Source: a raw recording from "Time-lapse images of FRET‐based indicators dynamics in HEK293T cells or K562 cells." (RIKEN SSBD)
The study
FRET-based indicators of binding between clustered protocadherins, adhesion proteins involved in neuronal self-recognition, are tested at contacts between live human HEK293T cells. The collection compares original with optimized linkers and matched with mismatched protocadherin pairs.

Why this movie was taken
It is one of several recordings of γB2 donor cells beside γB2γA3 chimera acceptor cells, a pair differing in EC2-EC3 (from γA3 in the chimera), with optimized linkers. Separately transfected populations were mixed and imaged 24 h later. Top panel, cyan: mTurquoise2 in EC1 of γB2 (donor, 405 nm excitation). Bottom, yellow: Venus in EC5 of the chimera (acceptor, excited directly at 515 nm; not a FRET channel). Both proteins lack the intracellular domain. Both panels show the same 27.6 x 7.2 µm field in one confocal plane, 0.046 µm per displayed pixel. 60 frames, about 1.03 s apart, 0 to 60.8 s. Between frames 10 (9.2 s) and 11 (10.3 s), a 515 nm pulse was aimed at an undrawn 2.8 µm circle, about 68% from the left and 50% from the top of each panel. In this assay, donor brightening there would indicate FRET. Lightly smoothed; fixed contrast per channel; no drift or fading correction; brightest pixels saturate. Temperature unknown.

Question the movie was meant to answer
Does donor brightness in the targeted spot change after the acceptor-bleaching pulse, compared with the rest of the contact?

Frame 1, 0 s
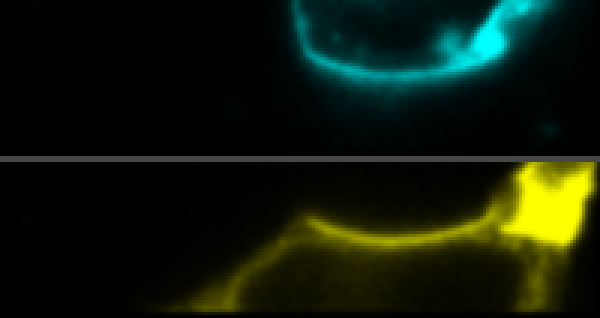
Two HEK293T cells meet along a curved contact, where protocadherins on one membrane can reach those on the other. In clustered protocadherins generally, EC1 to EC4 of opposing molecules bind antiparallel, EC1 against EC4 and EC2 against EC3 (PMC8901172). That arrangement would bring mTurquoise2 in EC1 of γB2 close to Venus in EC5 of its partner, allowing FRET that quenches the donor. Here the chimera keeps γB2's EC1 and EC4 but carries γA3's EC2-EC3, so strong trans-binding is not expected. Destroying Venus locally will test this: bound donors should brighten, whereas unbound donors should not.

Before the pulse, the γB2 cell's rounded membrane fits into the chimera cell's concave edge, and both proteins trace the same arc, so they are at the surface and apposed. Both are also denser there: γB2 is roughly 1.5 times as bright at the contact as on the donor cell's nearby free side, and Venus about 2.5 times as bright as on the acceptor's free flank. Some retention at the contact, weak trans-affinity or local membrane folding could each cause that; light microscopy cannot tell apposition from binding. The intense donor and Venus accumulations near one end of the contact are mostly offset from each other; they are probably folded or internal membrane, or in Venus's case perhaps a neighbouring cell, rather than a shared adhesion site. Donor brightness alone does not yet reveal FRET.

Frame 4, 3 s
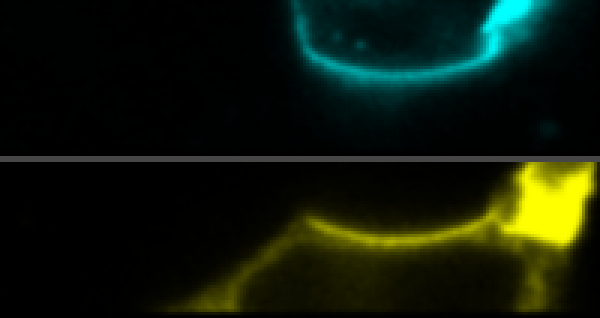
The γB2 cell quickly rearranges donor-rich material at one end of the contact while the contact itself holds still. The bright accumulation there keeps its place for the first second, then over the next two shifts a micrometre or more up the donor cell's side, and the softer patch beside it inside the cell fades away. The Venus arc and neighbouring bright mass stay put, so this is not whole-field drift. Such coherent movement in seconds is hard to explain by single proteins diffusing in the membrane; more likely a fold, ruffle or large internal compartment is moving or leaving the focal plane. Its independence from Venus strengthens the view that it is not a shared adhesion site.

With the bulk of it gone, the stretch of contact leading to that corner is left as a thin γB2 membrane, but the corner itself stays brighter and thicker than the rest, so some folded membrane remains. Along the middle, including the future target, both proteins are essentially unchanged. Donor brightening near that end would therefore need caution, since traffic alone can alter it.

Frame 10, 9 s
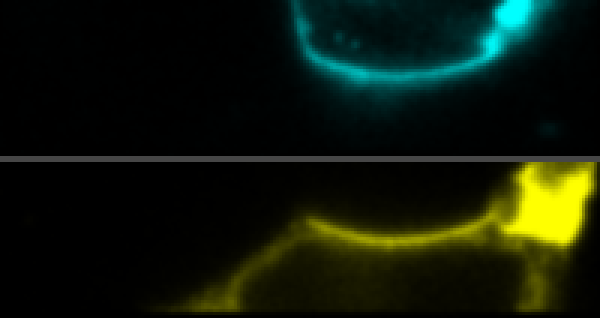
The contact is now at a steady baseline: the γB2 membrane and the chimera's Venus arc keep their position and nearly their brightness across the middle, including the target. Neither protein is visibly building up or being lost there, so the coming pulse has a usable reference, although stability says nothing about binding.

The donor cell's membrane remains active elsewhere. From about 5-6 s, γB2 strengthens a small thickening on the contact just beside the target, with no matching Venus change. It is still there at 9 s, and its edge reaches toward the target. A local fold or a vesicle lying against the membrane could explain this, and it shows that donor can brighten before any acceptor is bleached. Two γB2 puncta inside the cell, probably endocytic or secretory vesicles, move only a few tenths of a micrometre. At the accumulation end, the donor-rich material rounds up and narrows from the brighter corner of the contact.

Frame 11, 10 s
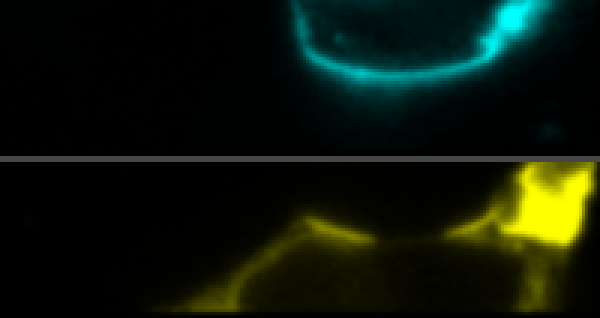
The pulse has destroyed Venus fluorescence on the chimera along roughly 3.5 µm of contact, while the γB2 membrane opposite still runs unbroken through the gap. The chimera protein itself is probably still there, since bleaching removes its light rather than its adhesion domains. Only about 13% of the Venus signal is left in the target, so most local acceptors that could have quenched the donor are disabled, making this a strong test. The flanking contact also loses some 10-20%, so it is a slightly bleached reference. The gap's ends rise over only about 0.7 µm, so little unbleached chimera has diffused in yet, though a second or less is too short to call it immobile.

mTurquoise2 shows no jump within the gap: its brightness there is within 1-2% of the pre-pulse level, no more than it varies from frame to frame. FRET should be relieved immediately, so this favours little trans-binding, as expected for mismatched EC2-EC3. The thickening lies just outside the gap and predates the pulse. Elsewhere, one γB2 punctum is out of sight in this frame, perhaps only out of focus, and the donor-rich corner reshapes, continuing the earlier membrane activity.

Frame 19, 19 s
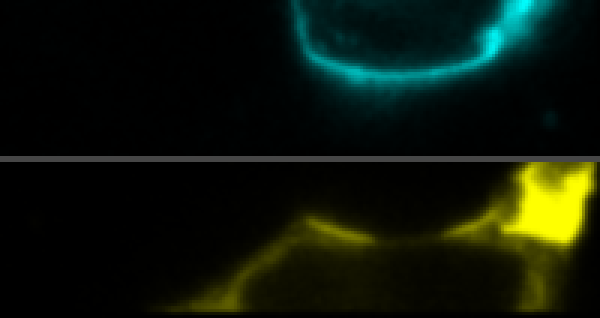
The γB2 membrane in the bleached stretch stays close to its pre-pulse brightness for nine seconds, with no rise that follows the Venus gap. Averaged over the gap it is only 2-3% up, and that is concentrated at one end, where the neighbouring thickening peaks at about 15-18 s and spreads across the gap's edge. The opposite half of the gap, with Venus just as dark, changes by 1-2% at most. Relief of FRET should have been immediate and spread over the whole gap, so this strengthens the case for little detectable trans-binding.

The chimera refills the gap very slowly. The faint Venus line across it recovers from about 13% to 18% of its starting brightness, much the same at the centre as nearer the ends, and the ends stay sharp. A small mobile pool could do this, but so could Venus returning from a reversible dark state, as YFPs and GFP can within seconds (PMC4169462). Without an intracellular domain, direct cytoskeletal anchoring is unlikely; cis-association or crowding at the contact probably slows the rest. Weak trans-binding in a geometry poor for FRET remains possible.

Beyond the gap, donor-rich material shifts and gathers into a thicker fold at the contact's corner. Two γB2 puncta are visible again from 11 s.

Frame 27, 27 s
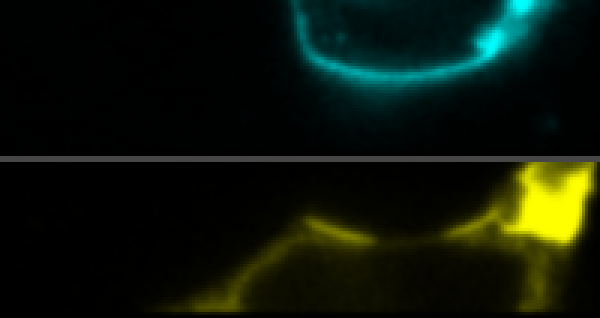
The chimera remains nearly immobile along the contact: 17 s after the pulse, the Venus gap still spans about 3.5 µm with distinct ends, and only a faint line crosses it, no brighter than at 19 s. Had the neighbouring chimera been diffusing freely, as many membrane proteins do, it should have visibly softened those ends by now. Most of it is probably held in cis-assemblies or by crowding, and weak trans-contacts could add to this.

Opposite the gap, γB2 stays continuous and within about 3% of its pre-pulse brightness. With acceptors still dark, the absence of a sustained donor rise again argues against much FRET. The small γB2 thickening beside the target fades between about 19 and 27 s, so it was a temporary fold or docked vesicle. The more mobile of the two γB2 puncta is last seen clearly at about 22 s; it may have left focus or fused.

At the contact's corner, donor-rich membrane bulges into the cell and fills into a compact mass by 23-26 s, separating at 24-25 s from the donor-rich material farther up the cell's side, then partly recedes. Venus there shows no matching change, suggesting membrane remodelling by the donor cell rather than adhesion.

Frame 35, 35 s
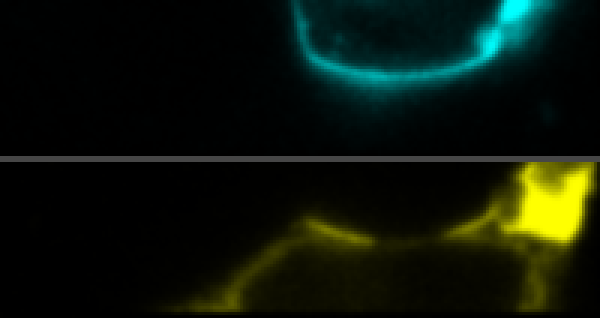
The chimera still barely exchanges along the contact: 25 s after the pulse, the Venus gap keeps its width and clear ends, with only a faint line across it. At 0.1 µm²/s, a plausible rate for a mobile membrane protein, molecules would have spread about 2 µm by now, enough to blur those ends badly, so most chimera here is probably held in place. Only contact membrane was bleached, so the movie cannot say whether the partner cell causes this or whether cis-assembly alone does.

γB2 facing the gap still shows no rise that follows it. A slight thickening appears by 34-35 s, but at one edge of the gap, close to where the earlier one flattened; it looks like local membrane relief again, too late and too narrow to be relief of FRET.

At the corner, the donor-rich mass draws back from the cell interior into an upright fold against the membrane, while Venus beside it hardly changes.

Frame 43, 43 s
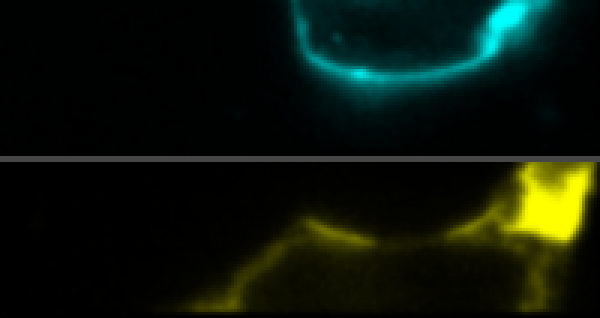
The γB2 cell carries a small donor-rich package along the inner side of the contact, straight through the bleached stretch. It emerges on the membrane near the gap's corner-side edge at about 37 s, pauses for a second, and brightens as it sets off. By 43 s it has passed the opposite edge, some 3.6 µm in 5 s without reversing. Its average of about 0.7 µm/s is made of uneven steps, roughly 0.4 to 1.2 µm/s. Such directed movement is far faster than diffusion would give; it fits a vesicle or tubule pulled by a motor, probably on microtubules, though a travelling membrane fold is possible. It ends near the earlier thickenings, making a docked carrier more plausible for those too.

This passage briefly raises γB2 inside the target by about 7%, but a moving spot seen 27 s or more after the pulse is not relief of FRET. The membrane behind it falls back to slightly below its former brightness, so there is still no sustained donor rise.

The Venus gap keeps its width and ends, so the chimera remains mostly held in place. At the corner, the donor-rich fold keeps reshaping without a Venus counterpart.

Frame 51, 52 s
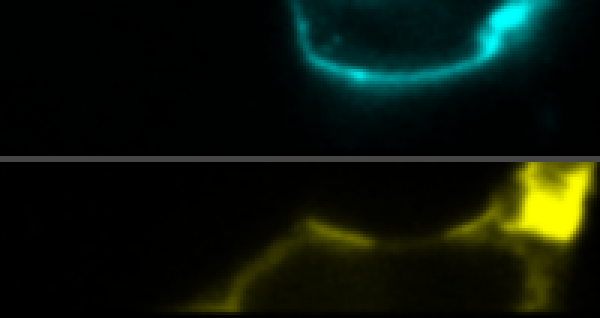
The γB2 package has stopped travelling: after its fast run it stays for the whole nine seconds just beyond the bleached stretch, shifting by no more than about 0.2 µm and keeping nearly all its brightness. Such a stop fits a carrier that has left its track and docked, near where the earlier thickenings sat. It shows no clear spread along the membrane. It has therefore probably not fused and released freely diffusing γB2, although a small fold, or γB2 as poorly mobile as the chimera, would look similar.

With the package out of the target, γB2 facing the gap is again thin and even, a few percent below the neighbouring contact rather than above it. The Venus gap keeps its ends 41 s after the pulse: they still rise over about 0.7 µm, with a change of less than 0.1 µm. That puts diffusion of most chimera below roughly 0.001 µm²/s, so acceptors there remain mostly dark and the absence of a donor rise still counts against strong FRET. The corner fold reshapes only modestly.

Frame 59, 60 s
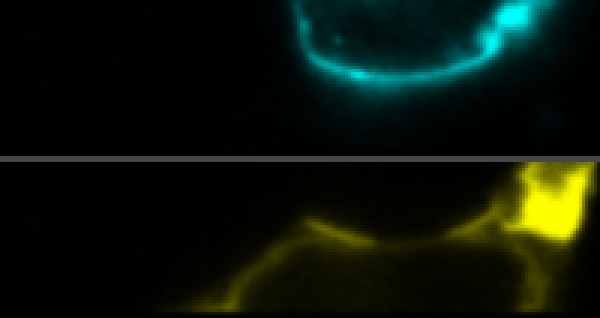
The contact ends the minute with most local acceptors still disabled and no gain in donor. Fifty seconds after the pulse, the chimera's Venus gap keeps its width and ends, with only a faint line across it, so most chimera has stayed in place. Opposite it, γB2 remains thin and continuous, about 8% below its pre-pulse brightness, while the flanking contact has fallen by a little less. The answer is therefore no: this mismatched pair shows no sustained donor brightening, as expected if its EC2-EC3 domains cannot pair well. The assay can detect binding: in two matched γB2-γB2 recordings of the same collection, the same pulse raised the donor by about 28% and 44% within a second, and it stayed up.

The stalled γB2 package holds its position beside the gap, consistent with docking or a stable fold. At the corner, the donor-rich fold narrows again from about 57-58 s into two masses joined by a neck, less deeply than it had at 24-34 s before rejoining, so this is a repeated reshaping. Faint γB2 haze gathers inside the cell beside the lower one from about 55 s and is clear by 59-60 s. Venus there does not follow, so this is probably the donor cell's own membrane remodelling.

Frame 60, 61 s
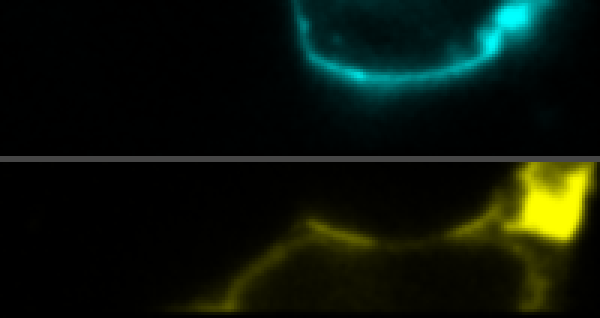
The system did not visibly change in this last second. The γB2 membrane facing the bleached stretch stays thin and continuous, the chimera's Venus gap keeps its ends, and the stalled γB2 package remains beside it. The narrowed donor-rich fold at the corner and the faint γB2 haze inside the cell also persist, though one more second cannot show whether the fold will separate or rejoin.

The reading therefore stands: with most local acceptors dark for about 50 s, this mismatched pair shows no donor rise that tracks the loss of Venus. Soft γB2 signal on the acceptor side of the line, probably membrane slanting out of the focal plane, adds a few percent of uncertainty, so a very small FRET fraction could still hide. The chimera's poor mobility despite no detectable FRET remains unexplained; cis-assembly or crowding is my best guess, since γB2's membrane-proximal domains, which this chimera keeps, dimerise weakly in solution (PMC5106212). Bleaching its free flank would test whether the contact is needed.

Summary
Clustered protocadherins bind antiparallel across cell contacts, with EC2-EC3 largely setting whether partners match. Binding should bring mTurquoise2 on γB2 close enough to Venus on the chimera to be quenched, so destroying Venus should brighten bound donors. Here the γA3 EC2-EC3 in the chimera should discourage binding.

From 0 to 9 s, both proteins lined the same contact, each denser there than on nearby free membrane, while donor-rich membrane at one corner reshaped within seconds. By 10 s the pulse had darkened Venus along about 3.5 µm of contact to 13%, leaving γB2 continuous opposite. The gap kept its width and ends to 61 s with only a faint line across it, so most chimera stayed in place. A γB2 thickening beside the gap peaked at about 15-18 s and faded by 27 s. At about 37-43 s, a γB2 package crossed the bleached stretch, then stopped beside it. The corner fold kept remodelling, parting into two masses at about 24-34 s, rejoining, and narrowing again from about 57-58 s.

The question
No: γB2 in the target showed no sustained brightening attributable to acceptor loss. Over the first ten seconds after the pulse it averaged 2-3% above its earlier level, but the gain sat at the gap's edge beside the thickening, which predates the pulse; the other half of the gap changed by 1-2% at most. By 44-61 s it was about 8% below. The brief rise at about 38-42 s was a moving package, far too late to be FRET relief. In two matched γB2-γB2 recordings of the same collection, the donor rose by about 28% and 44% at once and stayed up, so binding of that strength would have been seen. Absence of detectable FRET fits weak trans-binding but cannot prove none.

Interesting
1. The chimera barely exchanges along the contact for 50 s, despite lacking an intracellular domain: the gap's ends change by less than 0.1 µm, putting most of it below roughly 0.001 µm²/s. Early recovery of about 5% could be a small mobile pool or Venus leaving a reversible dark state. Cis-assemblies or crowding could hold the rest; weak trans-contacts in a geometry poor for FRET are possible, and the denser signal at the contact (about 1.5-fold for γB2, 2.5-fold for Venus) leaves that open. I am confident of the slow exchange, but not of its cause. Bleaching the free flank, and testing cis-interface mutants, would separate these.

2. The γB2 package covered about 3.6 µm in 5 s, in uneven steps without reversing, then stalled near earlier thickenings. Motor-driven delivery to a docking site is likely, but a membrane fold could travel too. Nocodazole, a microtubule marker and a pH-sensitive γB2 tag would test transport and fusion.

3. Donor-rich membrane at the corner reshapes within seconds without matching Venus changes. Ruffling or macropinocytosis is plausible, with low confidence from one plane. Fast z-stacks with a membrane dye, an actin marker and actin inhibitors would distinguish folds from internal compartments.

